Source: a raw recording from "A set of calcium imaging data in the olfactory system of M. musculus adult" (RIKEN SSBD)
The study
The authors use in vivo two-photon GCaMP imaging at several levels of the adult mouse olfactory system (sensory neuron cell bodies, their axon terminals in glomeruli, mitral/tufted cells) to compare activity during nasal airflow and during odors.

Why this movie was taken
It is one trial (field anterior3, trial 1) of a series repeating nasal airflow at rates 50, 100, 200 and 300 (probably mL/min); here 300. The field shows olfactory sensory neuron axon terminals in olfactory bulb glomeruli, labelled with GCaMP (variant not recorded; brighter when calcium rises). Both panels show the same 509 x 509 µm field, 1.99 µm per pixel. Left: fluorescence, fixed contrast, lightly smoothed. Right: dF/F against the mean of 0-9 s, blurred 4 µm: black no change, red to yellow to white increase, blue to cyan decrease. 104 frames, 0.429 s apart, 0 to 44.2 s, 3-frame running mean. Airflow times are not recorded; onset near 13 s is inferred, offset unknown. There is no breathing trace and no motion or bleaching correction; the scan is too slow to resolve sniffs, and fast flicker or banding may be aliasing.

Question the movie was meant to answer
Does calcium in sensory axon terminals change during nasal airflow without a named odor, and if so, where and when?

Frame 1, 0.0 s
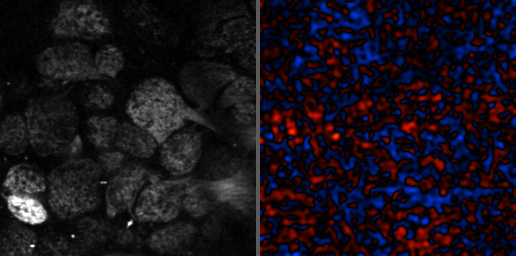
Olfactory sensory axons end here in glomeruli, the rounded territories about 50-110 µm across where they pass signals from the nose to the bulb. From other work, each glomerulus gathers axons from neurons expressing the same odorant receptor, so each one reports the activity of one receptor type. Spikes reaching the terminals open calcium channels, and the calcium both brightens GCaMP and drives glutamate release onto mitral, tufted and periglomerular cells. The fine dark mottling inside each glomerulus is probably the unlabelled dendrites of these partners, and the dark gaps between glomeruli probably hold periglomerular cell bodies and vessels. Axon bundles taper into the large central glomerulus and fan in beside the lower ones.

The experiment asks whether airflow without a named odor excites these axons. Many sensory neurons are known to respond to mechanical pressure through the same cAMP cascade that odorants use, though trace odors in the air could also act.

For now the terminals are at baseline: dF/F is a fine-grained mix of small rises and falls that follows no glomerular outline, and its faint horizontal bands could be motion or aliased breathing. The very bright lower-left glomerulus need not be active, since resting brightness also depends on GCaMP expression and axon density.

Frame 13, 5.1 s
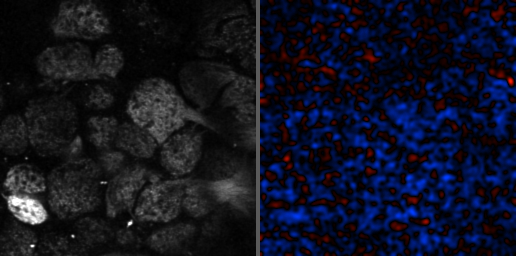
The sensory terminals are still at rest, and no glomerulus has separated from its neighbours. What changes is a weak drift shared across the field: dF/F leans slightly positive around 1-2 s, is mixed by about 3 s, and leans slightly negative by 4-5 s, most clearly through the central and lower glomeruli. Because the dip runs across glomeruli and the gaps between them, it does not look like one receptor type falling silent.

A common fall in resting calcium is possible. In other work, breathing alone drives rhythmic input to many glomeruli, so slower or shallower breaths could lower calcium in many axons together. A small focus shift, bleaching or aliased breathing would look much the same, and dF/F is measured against the mean of this same period, so early highs must be offset by later lows. Steady bleaching would keep falling; a physiological or focus fluctuation could recover. An airflow response will have to exceed this drift, and probably respect glomerular borders.

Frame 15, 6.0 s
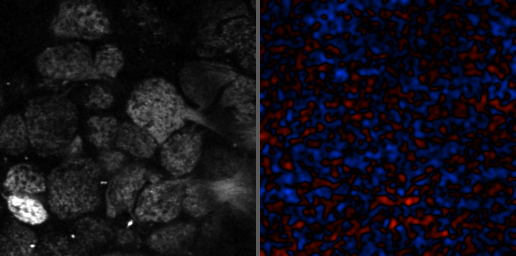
The terminals come back toward their resting level, and still no glomerulus stands out. The shared dip of 5.1 s shrinks at 5.6 s and by 6.0 s has given way to a fine mix of small rises and falls, across glomeruli and gaps alike. This quick recovery argues against steady bleaching as the cause of the dip. It leaves a brief common change in calcium, perhaps from one weaker or delayed breath, or a small focus shift or aliased breathing; without a breathing trace these cannot be separated.

The strongest rises are thin horizontal streaks in and below the paired lower-central glomeruli. One crosses the dark cleft between the two, and another follows the lower edge of the right-hand one. Axons of one receptor type firing together should brighten a whole glomerulus and stop at its border, so these streaks are more likely slight tissue movement during scanning than a sensory response.

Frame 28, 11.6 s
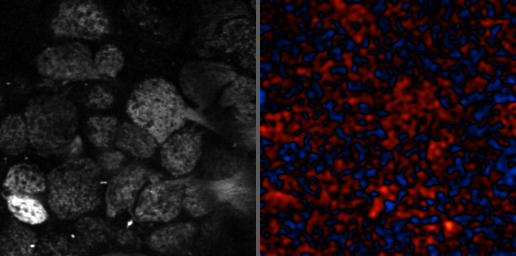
The sensory terminals drift slightly above baseline together, and still no receptor type separates from the rest. The rise begins unevenly around 7.7-8.6 s, mainly in the lower half, and by 10-11 s spreads over most glomeruli and some of the gaps between them. A faint gain of about 3% fills the large central glomerulus at 10.7 s and is still there at 11.6 s, but several dimmer glomeruli at the left and among the lower ones gain just as much. The outline shows there because that glomerulus is large and densely labelled, so it is weak evidence that one receptor type carries more calcium.

This comes before the inferred airflow onset, so a stronger breath or a common rise in spontaneous firing is a possible cause. Movement or refocusing is at least as likely: the cleft between the paired lower glomeruli darkens while its flank brightens, and another bright spot sits at the edge of the lowest glomerulus. The rise, no larger than the swings earlier in the baseline, further argues against steady bleaching and is not an airflow response.

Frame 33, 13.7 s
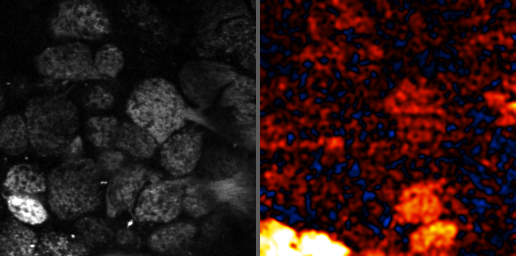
Sensory axons of particular receptor types now fire, and calcium floods their terminals: this is the first convincing response, close to the inferred airflow onset. The weak rise of 11.6 s fades by 12.9 s, so it was not the start of this. At 13.3 s two dim neighbouring glomeruli at the lower-left edge light up, and by 13.7 s they saturate the dF/F scale and visibly brighten in raw fluorescence. The right-hand paired glomerulus and the one below it follow more moderately, each filled to its border, as shared-receptor axons should be. A patch at the right edge also rises; the central glomerulus gains less, and its striping could be motion or aliased breathing.

The very bright lower-left glomerulus barely changes, so resting brightness does not predict responsiveness. Such selectivity is hard to explain by focus shift, but fits either receptor-dependent mechanosensitivity or trace odors. Either would probably act through cAMP-gated channels in the cilia, driving spikes to these terminals. Frame averaging blurs the exact onset order.

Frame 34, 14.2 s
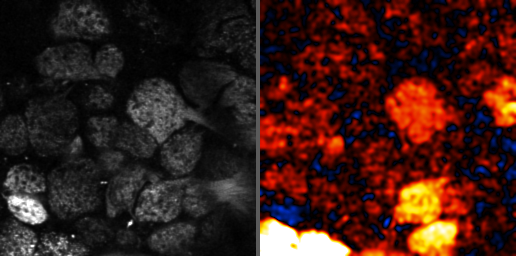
The sensory response strengthens and reaches more receptor types, with calcium still climbing in terminals that had only begun to rise. The central glomerulus, striped and weak at 13.7 s, now brightens through its whole outline, which makes motion or aliasing an unlikely main cause: its axons are probably firing together. The right-hand paired glomerulus, the one below it and the right-edge patch all gain strongly, while much of the tissue between them stays near or below baseline. The lower-left edge pair is off scale in dF/F, but its raw fluorescence is still rising steeply, so its axons have not yet reached a balance either.

The different amplitudes probably reflect how strongly each receptor type is driven, plus GCaMP's slow build-up over successive spikes. Frame averaging alone would stretch an abrupt onset over about three frames, so the apparent recruitment order is uncertain.

The very bright lower-left glomerulus now dips slightly as a patch. Presynaptic inhibition through GABA-B or dopamine D2 receptors could lower its calcium; periglomerular cells release GABA, while dopamine comes from short-axon cells, which also release GABA and link many glomeruli (PMC7304284). Reduced spiking or a small shift of such bright tissue could do the same.

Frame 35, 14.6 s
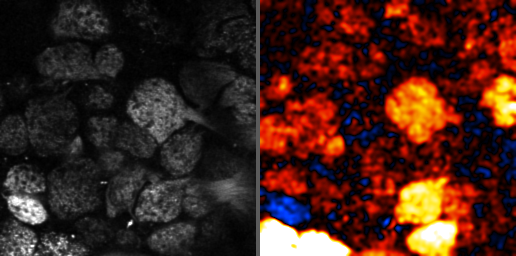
The receptor-specific response keeps building, while one glomerulus goes the opposite way. Calcium climbs further in the central glomerulus, the right-edge patch and the right-hand paired glomerulus, and the one below it now nears the top of the scale. Continued spiking is probably adding calcium faster than terminals clear it, though GCaMP's lag and frame averaging also stretch the rise. Dimmer glomeruli at the left and a small bright wedge beside them gain more modestly, so weakly driven receptor types may be joining.

The dip in the very bright lower-left glomerulus deepens and fills its outline, while the glomerulus touching it above is mildly raised. Sideways movement should instead pair gains and losses at opposite edges. Reduced spontaneous firing of its axons, or presynaptic inhibition spreading from the strongly active pair below, could lower its calcium; in other work such inhibition acts largely within a glomerulus. A focus change or light absorption by local blood remains possible.

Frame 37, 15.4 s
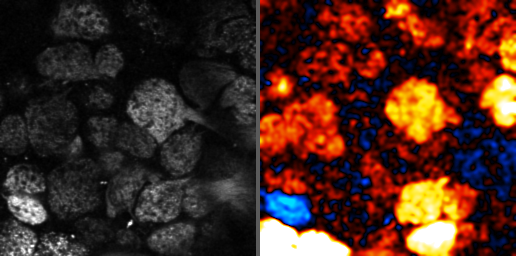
The receptor-specific response now separates into terminals that are levelling off and terminals still gaining calcium. The right-hand paired glomerulus stops climbing at about 15.0 s and begins to ease, the central one nearly holds, and the dim glomeruli at the left level off too. The lower-left edge pair, off scale in dF/F, has also flattened in raw fluorescence. In all of these calcium entry and clearance may be coming into balance.

Other receptor types are still being recruited. The right-edge patch and the small dim glomerulus beside the right-hand paired one keep rising, and dim glomeruli along the upper margin and at the upper-right edge, hardly active at 14.2 s, now gain clearly, as does a tiny bright focus at the left. Two seconds after onset, frame averaging alone cannot explain this continued rise; weaker or slower drive and GCaMP's lag probably do.

The very bright lower-left glomerulus falls further throughout its outline, consistent with less spiking or presynaptic inhibition of its axons. A second, fainter and more diffuse decrease grows in the dim tissue between the right-edge patch and the axon bundle below it. Because it fills no clear glomerulus, increased light absorption by blood or a focus change is at least as likely there as lower axonal calcium.

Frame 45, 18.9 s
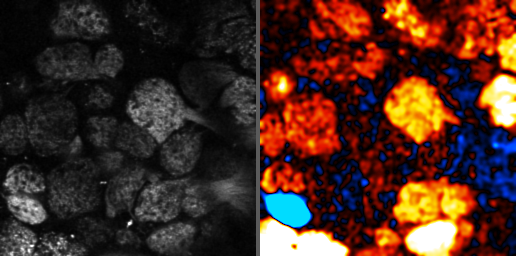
Under what looks like continued drive the sensory axons diverge: some receptor types hold or build their calcium while others already adapt. The central glomerulus stays near plateau to 18.9 s, and the right-edge patch and the glomerulus below the pair still gain slightly. This suggests repeated firing, perhaps renewed with each breath, that roughly balances calcium clearance. The right-hand paired glomerulus instead falls from its 15.0 s peak of about 41% to 30%. The lower-left edge pair, off scale in dF/F, visibly sags in raw fluorescence, losing roughly a sixth to a quarter of its gain, and the small wedge at the left fades. So the most strongly driven axons are not the steadiest; adaptation in the cilia or growing presynaptic inhibition would both fit.

Late recruits fill in meanwhile. The small dim glomerulus beside the right-hand paired one climbs until about 17.2 s and levels off, a small one left of the lowest glomerulus grows from about 15-16 s to 17 s, and the upper and upper-right glomeruli reach their plateau.

The very bright lower-left glomerulus falls off the bottom of the scale by 16.7 s and keeps dimming in raw fluorescence, while the glomerulus touching it gains. That sharp border makes blood absorption or refocusing less likely. Its axons probably lose tonic calcium, through less spiking or presynaptic inhibition. The diffuse right-hand decrease persists without a glomerular outline.

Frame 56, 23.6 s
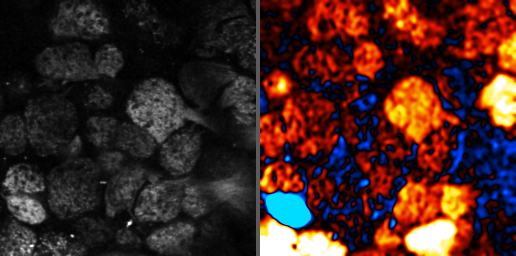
The sustained response runs down, unevenly across receptor types. The central glomerulus holds until about 20.6 s, then eases through its whole outline to about three quarters of its plateau. The right-hand paired glomerulus, already adapting at 18.9 s, falls further, and the upper-right glomerulus loses about a quarter of its gain. The large, weakly driven glomerulus at the left drops to about half its plateau, and the small wedge below it slips just under baseline.

The small dim glomerulus beside the right-hand paired one changes less, and the small round glomerulus in the upper field even creeps upward. Such differences argue against bleaching alone and suggest receptor-specific adaptation, perhaps calcium feedback on the cilia's transduction channels, or growing presynaptic inhibition. In other work, reduced glomerular odor responses after prolonged stimulation were traced mainly to adaptation of the sensory neurons in the nose (PMC4585128).

The lower-left edge pair stays near the dF/F ceiling, but its raw fluorescence declines and turns sharply down between 23.2 and 23.6 s. Because the central glomerulus is still steady, this could be the edge pair's own faster loss or the first sign that common input is ending. The suppressed glomerulus levels off at its lowest raw fluorescence, roughly 40% below rest, at about 22-23.6 s.

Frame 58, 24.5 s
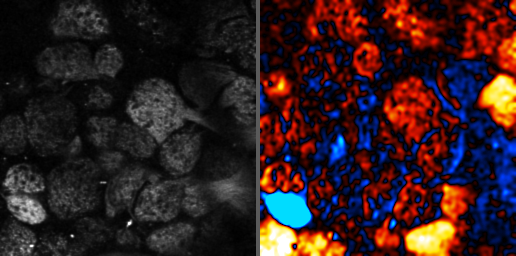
Calcium now falls quickly in nearly all responding terminals together, as expected if the sensory axons have lost much of their common drive. Within 0.9 s the central glomerulus loses more than half of its gain through its whole outline, and the right-hand paired one breaks up toward baseline. The glomerulus below the pair, the upper-right glomeruli and the lower-left edge pair drop as well, the right-hand edge member losing about two thirds of its raw gain. This is the fast, shared fall I expected when airflow ends, so it probably stopped near 23-24 s, about ten seconds after onset; the edge pair's sharp turn at 23.6 s was then its beginning. A missed breath is an alternative.

The right-edge patch does not fall as one: its lower part drops with the rest while its upper part lags, so it probably contains two glomeruli of different receptor types.

With fewer spikes, terminal pumps and exchangers probably clear calcium, while GCaMP unbinds slowly. Gaps also darken slightly, and the tissue has shifted sideways by about a micrometre, but the responders lose most. The suppressed glomerulus remains off scale low in dF/F, yet its raw fluorescence begins to rise as the others fall, which ties its loss of calcium to the same drive. The left wedge sinks further below baseline.

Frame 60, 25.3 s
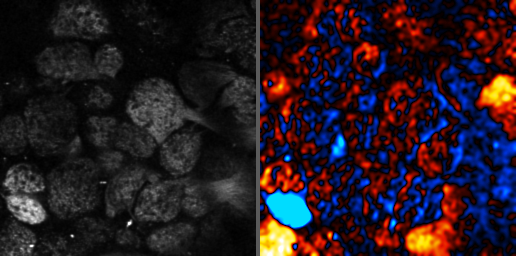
The sensory terminals keep clearing calcium, and weakly driven receptor types are nearly back to rest while a few strong ones stay raised. The central glomerulus, still filled at 24.5 s, breaks into a near-baseline mix of small rises and falls, and the right-hand paired one is now slightly negative. The small dim glomerulus beside it loses most of its gain, as does the right-hand member of the lower-left edge pair.

The right-edge patch now splits clearly: its lower part is almost back to rest while its upper part keeps more than half of its earlier gain, as two abutting glomeruli of different receptor types would. The left-hand edge member and the glomerulus below the pair fall too but remain raised. Larger loads may take longer to clear, but the right-hand edge member had the largest gain and clears fastest, so lingering firing in some receptor types, perhaps from odor retained in mucus, becomes a better explanation. The continuing decline makes a single missed breath less likely and supports the end of airflow.

The suppressed glomerulus is still off scale low in dF/F, but its raw fluorescence has already regained about a quarter of its loss. Its tonic spiking is probably returning, or presynaptic inhibition is fading. The thin negative lines along the central glomerulus's border and axon bundle fit the slight sideways tissue shift.

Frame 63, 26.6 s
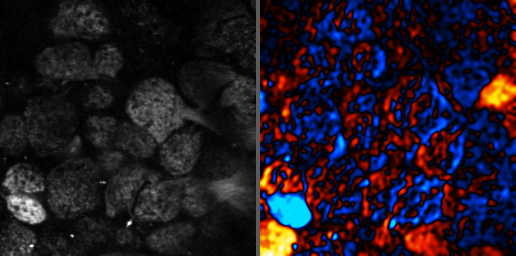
Most driven axons have now cleared their calcium, while the suppressed glomerulus continues a recovery that began with the shared offset. In raw fluorescence it has regained about two fifths of its loss, and its dF/F is only now leaving the bottom of the scale, with some internal texture. Recovery starting as the others fall, but taking longer than their fall, suggests that the lost drive had itself held these axons down; returning tonic spiking or slowly fading presynaptic inhibition would both fit.

The glomerulus below the pair falls steadily, and the upper and upper-right glomeruli are back near rest. The right-edge patch has shrunk to its upper part, which dims more slowly. The left-hand lower-left edge member also declines slowly from a high level while its right-hand partner is at rest, so decay still differs between receptor types, probably from lingering drive.

The right-hand paired glomerulus and the large left one lean slightly below baseline, and the left wedge recovers from a deeper dip, perhaps because spontaneous firing is briefly reduced after the response. Drift could mimic this: the glomerulus just below the central one pairs a gain on its left flank with a loss on its right, as a small sideways shift would.

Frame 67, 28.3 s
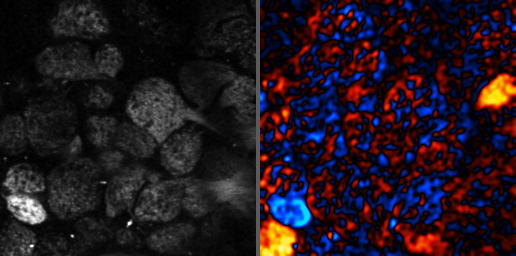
The suppressed axons regain calcium steadily, and the terminals that are still raised decline slowly and unevenly rather than simply decaying. The suppressed glomerulus lifts off the scale floor from its interior and left side by 27.5 s, and by 28.3 s only its upper and right rim is still strongly low. Tonic spiking is probably returning or presynaptic inhibition fading; the uneven rim could be a slight shift.

The upper part of the right-edge patch dips to about 27.5 s and then turns upward, while the left-hand lower-left edge member falls further before pausing, and the glomerulus below the pair stops fading at a low level. Clearance alone cannot raise calcium, so lingering firing, perhaps from retained odor or breathing-driven input, is likely in the patch. A small rise appears elsewhere too, so part of the upturn may be a fluctuation shared across the field.

The diffuse right-hand decrease returns to near baseline as the paired gain and loss below the central glomerulus evens out, which favours tissue or focus movement, though recovering blood flow could contribute. The right-hand paired glomerulus remains slightly below baseline.

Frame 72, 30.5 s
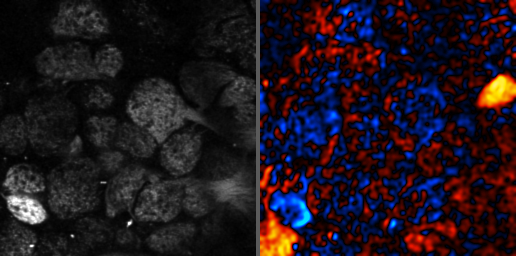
Most sensory axons are near rest, but one receptor type regains calcium about seven seconds after the inferred offset: the upper part of the right-edge patch brightens again over these two seconds. Pump clearance and GCaMP unbinding can only lower the signal, and the field's sideways shift does not account for it, so renewed firing, perhaps from retained odor or altered breathing-driven input, is the better guess, although a change in depth cannot be excluded. The left-hand lower-left edge member keeps falling slowly, now at about half its 25.3 s level in raw fluorescence, and the glomerulus below the pair holds a patchy remnant. A halving time near five seconds is long for GCaMP itself and suggests drive that wanes gradually.

The suppressed glomerulus keeps regaining calcium slowly: its interior approaches baseline in places, but its lower-right rim stays low. That lopsided remnant suggests some tissue shift on top of real recovery.

The central glomerulus leans slightly negative by 30.5 s, mostly away from its left rim, which was raised around 29 s, so movement could explain much of this. The right-hand paired glomerulus drifts back to a mix around baseline by 30.0 s, which weakens the case for a lasting undershoot there; the large left one stays a little low.

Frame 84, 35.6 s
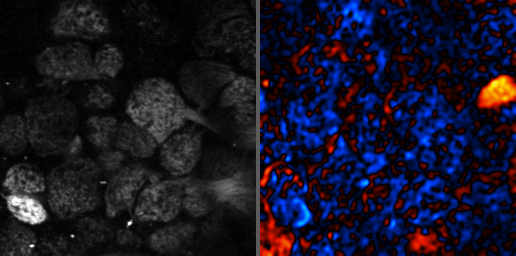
The remaining after-responses part ways more clearly. The left-hand lower-left edge member continues the gradual decline it has shown since offset and by 35.6 s keeps only a small gain, as its axons' lingering load or drive runs out. The upper part of the right-edge patch wavers but remains strongly raised about twelve seconds after the inferred offset. It more likely receives lingering input, from retained odor or breathing, though a focus change could add to it.

The suppressed glomerulus comes close to baseline by about 33.5 s and then dips slightly again, with its lower-right rim still lowest. Paired gain and loss beside a small bright spot below the paired glomeruli points to a persistent sideways shift, which could explain part of that rim.

The second dip is not its own: by 35.6 s a mild decrease spreads over many glomeruli and gaps, like the one at 5.1 s. A shared fall in breathing-driven input, movement, refocusing or aliasing could each cause it; it is not receptor-specific inhibition.

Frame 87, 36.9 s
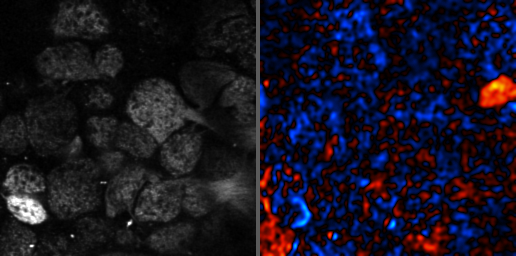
The slight calcium dip shared by many sensory terminals at 35.6 s is lifting, yet the strongest after-response drops. Over 1.3 s the upper part of the right-edge patch loses about a third of its remaining gain while its surroundings hold or recover, so the loss belongs to that receptor type and not to the common fluctuation. It stays clearly raised about thirteen seconds after the inferred offset; waning odor-driven or breathing-driven firing would fit, though a local change in depth could contribute. The lower-left edge member and the glomerulus below the paired ones keep only modest, patchy gains.

The central and lower glomeruli return to a mix of small rises and falls, although glomeruli farther up still lean negative. As at 6.0 s, such recovery argues against bleaching alone, but a breathing-driven fluctuation cannot be separated from refocusing or movement.

The very bright suppressed glomerulus now reaches near-baseline calcium across much of its interior, leaving a thin low crescent along its right edge. With small gains along the left borders of this bright pair, the crescent looks more like a sideways shift than inhibited axons.

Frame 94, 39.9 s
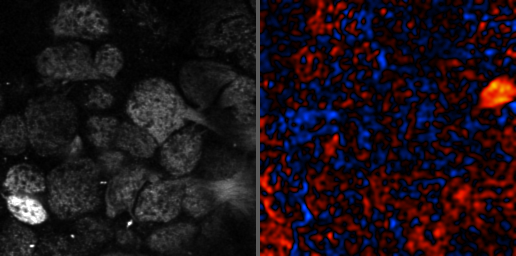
Most sensory axons stay near resting calcium, with one receptor type still clearly active: the right-edge patch shows no net fall over these three seconds. About sixteen seconds after the inferred offset, slow calcium clearance alone is an unlikely cause. Lingering odor or breathing-driven firing remains my best guess, though a lasting focus change could contribute.

The common dip of 35.6 s has lifted from the upper glomeruli too, and by 39.5-39.9 s a faint rise spreads through the paired and lower glomeruli and some tissue between them. It is strongest around the small dim glomerulus at the axon bundle, but ignores most borders, so breathing-driven input, refocusing or movement is likelier than a new receptor-specific response.

The suppressed glomerulus keeps only a fainter, thinner low rim, consistent with near-complete recovery plus a residual shift. The large left glomerulus remains slightly low, mostly in its upper half, perhaps from reduced spontaneous firing or drift. Recovery elsewhere argues against bleaching as the main cause.

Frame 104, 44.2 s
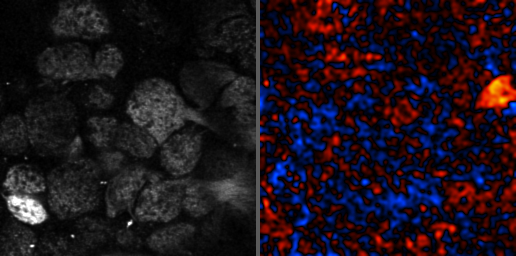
Most sensory axons finish the trial near resting calcium, and the upper part of the right-edge patch alone keeps a clear gain about twenty seconds after the inferred offset, easing only slightly. Its small loss along the lower-right border hints at a shift, but the field's remaining sideways displacement is about half a micrometre and does not explain a gain through the whole outline. The same part stays raised for many seconds in repeat recordings of this field at several flow rates, so a stimulus-linked after-response, from lingering odor or firing, is likelier than a chance focus change.

The faint lower-field rise breaks up unevenly. The small dim glomerulus at the axon bundle fluctuates but stays mildly raised, while the right-hand paired one hovers around baseline and ends about 2% low. Its left-hand partner ends slightly low as well, so this hardly exceeds the drift seen before airflow and is weak evidence for a receptor-specific difference.

At 44.2 s a mild decrease also crosses parts of the middle field and gaps while upper glomeruli show horizontal streaks, more like movement or aliased breathing than inhibition. The suppressed glomerulus stays recovered.

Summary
Axons of sensory neurons sharing an odorant receptor converge, from other work, on one glomerulus, where spikes admit calcium and trigger transmitter release. GCaMP therefore reports drive by receptor type. Until about 13 s the terminals rested, with only shared drifts of a few percent. From 13.3-13.7 s particular glomeruli filled to their borders: the dim lower-left edge pair most strongly, then the right-hand paired glomerulus, the one below it, the right-edge patch and the central glomerulus; upper and upper-right glomeruli joined over the next two seconds. The central glomerulus held a plateau, while the edge pair and the right-hand paired glomerulus adapted from about 15-16 s. The brightest glomerulus instead lost calcium from about 14 s, to roughly 40% below its resting raw fluorescence by 22-23.6 s. Near 24 s most responders fell together, probably as airflow ended, and the brightest began to recover at once, nearing baseline by about 37-40 s. The edge pair's left member declined slowly over about ten seconds, and only the upper part of the right-edge patch stayed clearly raised at 44.2 s.

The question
The movie largely answers it. Calcium clearly changes in sensory terminals without a named odor: selected glomeruli rise from 13.3-13.7 s (see 14.2 s), remain raised for about ten seconds (23.6 s), and mostly return toward rest (24.5-30.5 s). At least one falls instead. Their border-respecting, opposite changes and recovery argue against bleaching or focus shift as the main cause. Repeat recordings of this field, two more at 300 and one each at 200, 100 and 50, show the same onset near 13.3 s, and at 100-300 the same fall near 24 s. Sustained calcium in the central glomerulus and edge pair, and the depth of the fall in the brightest, grow with flow rate, so the changes are tied to the stimulus. Even at 50 the edge pair has a strong but brief onset response. Exact airflow times and breathing are unrecorded, and lower rates were seen once each. Other work reports airflow responses in about half of all glomeruli, with amplitudes that differ between them (PMC13116878). Mechanical drive cannot be separated here from trace odors.

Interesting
1. The brightest glomerulus loses calcium while its touching neighbour gains, in every recording compared. Sensory neurons fire spontaneously at rates that depend on their receptor (PMC13116878), so its axons may fire tonically and then be silenced in the nose. Presynaptic inhibition is the alternative, but GABA-B inhibition of these terminals is thought to act largely within a glomerulus (PMC7335155). I am confident of the decrease, unsure of its mechanism. Imaging the same receptor type's cell bodies, and blocking GABA-B and D2 receptors in the bulb, would separate these.

2. The right-edge patch splits after offset: its lower part clears at once, while its upper part stays raised about twenty seconds and even regains calcium around 28-30 s. It is probably two glomeruli. The upper part's after-response recurs in the repeats, so a chance shift is unlikely; retained odor or lingering firing is the better guess. A calcium-insensitive structural marker, breathing records and scrubbed air would test it.

3. The dim edge pair gives the largest dF/F, yet its members differ: the right-hand one clears within about three seconds of offset, the left-hand one over about ten. Both may be unusually airflow-sensitive or tuned to a trace odor, though low resting fluorescence inflates the ratio. Scrubbed air, graded flow and an odor panel, with absolute calcium measured by lifetime imaging, would help.

